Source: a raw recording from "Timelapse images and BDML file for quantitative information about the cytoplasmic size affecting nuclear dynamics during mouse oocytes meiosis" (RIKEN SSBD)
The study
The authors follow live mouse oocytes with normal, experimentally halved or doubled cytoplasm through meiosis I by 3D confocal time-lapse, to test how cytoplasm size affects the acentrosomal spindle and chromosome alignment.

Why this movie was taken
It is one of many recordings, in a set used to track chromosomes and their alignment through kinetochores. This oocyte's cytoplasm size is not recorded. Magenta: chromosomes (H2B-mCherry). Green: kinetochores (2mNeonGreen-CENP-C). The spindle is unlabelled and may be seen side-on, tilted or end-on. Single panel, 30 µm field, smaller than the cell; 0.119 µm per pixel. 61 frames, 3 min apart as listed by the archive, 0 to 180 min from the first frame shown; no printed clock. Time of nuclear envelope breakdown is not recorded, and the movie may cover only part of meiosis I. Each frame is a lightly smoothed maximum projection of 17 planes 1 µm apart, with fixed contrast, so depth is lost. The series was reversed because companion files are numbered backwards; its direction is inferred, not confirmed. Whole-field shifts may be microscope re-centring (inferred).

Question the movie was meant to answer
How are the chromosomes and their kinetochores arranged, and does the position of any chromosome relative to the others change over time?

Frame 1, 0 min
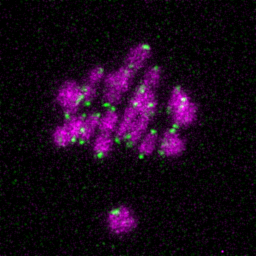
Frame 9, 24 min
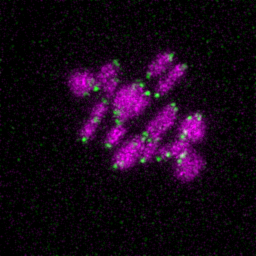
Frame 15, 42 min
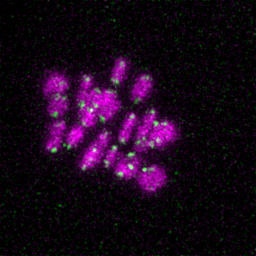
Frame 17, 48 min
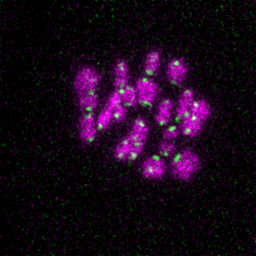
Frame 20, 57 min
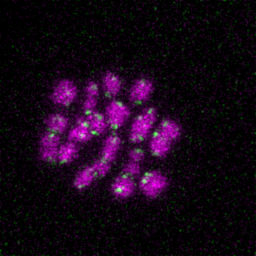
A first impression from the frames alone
The late chromosome may travel along the spindle direction with its kinetochores turned sideways, not leading. Relative to its nearest neighbours, the lone chromosome moves obliquely toward one flank of the array, not by the shortest route to the group centre. By eye this path lies within roughly 10 to 15 degrees of the long axes of the neighbouring bivalents, which probably mark the spindle axis. Its CENP-C cluster (two nearby spots at 15 min) stays on the inward-facing side, at a large angle to that path. This corrects the earlier note that CENP-C leads the movement: the kinetochores face the array but do not clearly point along the travel. It fits a bivalent sliding along the outside of the spindle with kinetochores touching the surface (lateral transport, for example by CENP-E or on bundled microtubules) better than an end-on tow. The geometry is read from the frames; the transport mode is a guess. Slow rotation of the array or motion in depth could alter the apparent path.

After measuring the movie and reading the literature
A late chromosome slides along the spindle's side
In one mouse egg cell, one late chromosome pair moved about 8 micrometres in the image to join the others, nearly parallel to the presumed direction of the (unlabelled) spindle, while its attachment sites faced sideways towards the other chromosomes instead of leading the way.

The proposed mechanism, lateral transport, cannot be tested here: microtubules and motors are unlabelled and depth is lost. What can be tested is the geometry, and it is clear for one chromosome in 1 of 4 movies.

At the start of this mouse oocyte movie one round bivalent lies alone, 13 µm from the centre of a group whose elongated bivalents share an axis. Over 18 min it joins the group's right flank. Against the centroid of the others it moved 8.0 µm at 50°, while the bivalents average 56°. Its axial distance fell from 10.9 to 3.0 µm while its projected sideways offset stayed at 7-8 µm, so it did not head for the group centre. Four neighbours used singly as references give paths 3-15° from the axis, and a rigid fit finds only 4° of in-plane rotation.

Could projection have produced this? The axis probably tilts: bivalent lengths and array spread allow about 40° at the start if frame 8 is flat. With that tilt and depth offsets up to 8 µm, held fixed, the net axial move is still at least 7 µm. The lone chromosome's 6.0 µm axial shift over frames 1-6 also exceeds the 2 µm seen among landmarks. Projection alone is therefore unlikely, but the 3D angles are unknown.

CENP-C stayed on one side at a mean of 134°, 84° from the path and 78° from the axis. The kinetochores face the array but do not lead in the image.

The interpretation is partly supported. Travel along the spindle's outside to the equatorial rim is already described for mouse oocytes in PMC12457643, the nearest paper opened. Sideways kinetochores do not show lateral attachment: a settled rim chromosome faces inward in the same way, and a bi-oriented pair pulled from both poles, a route known in human cells, could look alike.

Other movies limit generality. L2 is partial: kinetochores are 72-81° off the path, but the path is 21-30° off a poorly defined axis. L6 goes against it: returning, its kinetochores lie 4-13° from the path, and while moving outward they trail. In L9, viewed near end-on, kinetochores are about 25° from the path. The common feature is inward facing, within 50° of the array centre in 36 of 37 frames from four late chromosomes.

Frame order is inferred; CENP-C fading agrees weakly here but not in L2, and L9 ends in what looks like anaphase. The source paper could not be read. What remains is one 2D path-to-kinetochore angle that I did not find in the passages read.

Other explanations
1. A bi-oriented but off-equator rim bivalent is pulled to the equator by end-on fibres (about 20%). For: the two spots in frame 6 lie along 45°, near the axis; pulling of bi-oriented pairs is documented in human cells. Against: about 1 µm separation in one frame only; the chromosome is round while neighbours are 3-5 µm long.
2. Chromosome-arm forces or bulk flow move it, kinetochores passive (about 10%). For: kinetochores do not lead. Against: nothing decisive; microtubules are unlabelled.
3. Apparent path largely from tilt, rotation or depth (about 8%). For: axis tilt may change by up to about 40° over frames 1-8 and landmarks deform by up to 2 µm. Against: 4° in-plane rotation; the lone chromosome's 6.0 µm axial shift exceeds every landmark's; bounded tilt leaves 7 µm or more.
4. Series played backwards, so the chromosome leaves the array (2-5%). For: direction unconfirmed. Against: CENP-C fading (Spearman -0.68) runs forward, though L2 does not show this fading (+0.25); L9, reversed the same way, ends in what looks like anaphase.
5. End-on tow with kinetochores leading: disfavoured here in projection (84°), but it is closer to what L6 and L9 show.

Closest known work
NEAREST: PMC12457643 (opened, passages), mouse oocyte meiosis I. Its introduction says chromosomes congress along the spindle surface to the rim of the future equator, forming the prometaphase belt, citing Kitajima et al. 2011 (not opened). Same: organism, stage, surface route, rim destination. Left as new: one late chromosome's path with its kinetochore-to-path angle, in 2D, not found in the passages read.
PMC7253481 (opened, passages): lateral attachments predominate during spindle bipolarization in mouse oocytes. Same: supports a lateral state. Differs: no single-chromosome path in the passages read.
PMC5372006 (opened, passages): review of mitotic peripheral congression by dynein then CENP-E. Same: proposed mechanism. Differs: mitosis.
PMC4282051 (opened, passages): human cells; CENP-E sliding versus pulling of bi-oriented pairs, using the angle of the kinetochore pair to the spindle axis. Same: the two mechanisms at issue. Differs: somatic mitosis.
PMC5832872 (opened, passages): lateral attachments in the mitotic prometaphase rosette. PMC9101661 (opened, passages): review of polar chromosomes. Both mainly somatic mitosis.

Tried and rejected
Automatic rotation registration failed with a software error; replaced by centroid, landmark and rigid-fit references. Two kinetochore spots resolved in only 1 of 8 frames, so pair orientation is not claimed; the long axis of the CENP-C cluster was too scattered. In-plane rotation as the cause rejected (4°). My earlier statement that there was no sign of a large tilt is withdrawn: bivalent length and array spread allow about 40°; bounding it leaves 7 µm or more of axial travel. A general rule of kinetochores-sideways travel rejected: L6 4-13°, L9 about 25°.

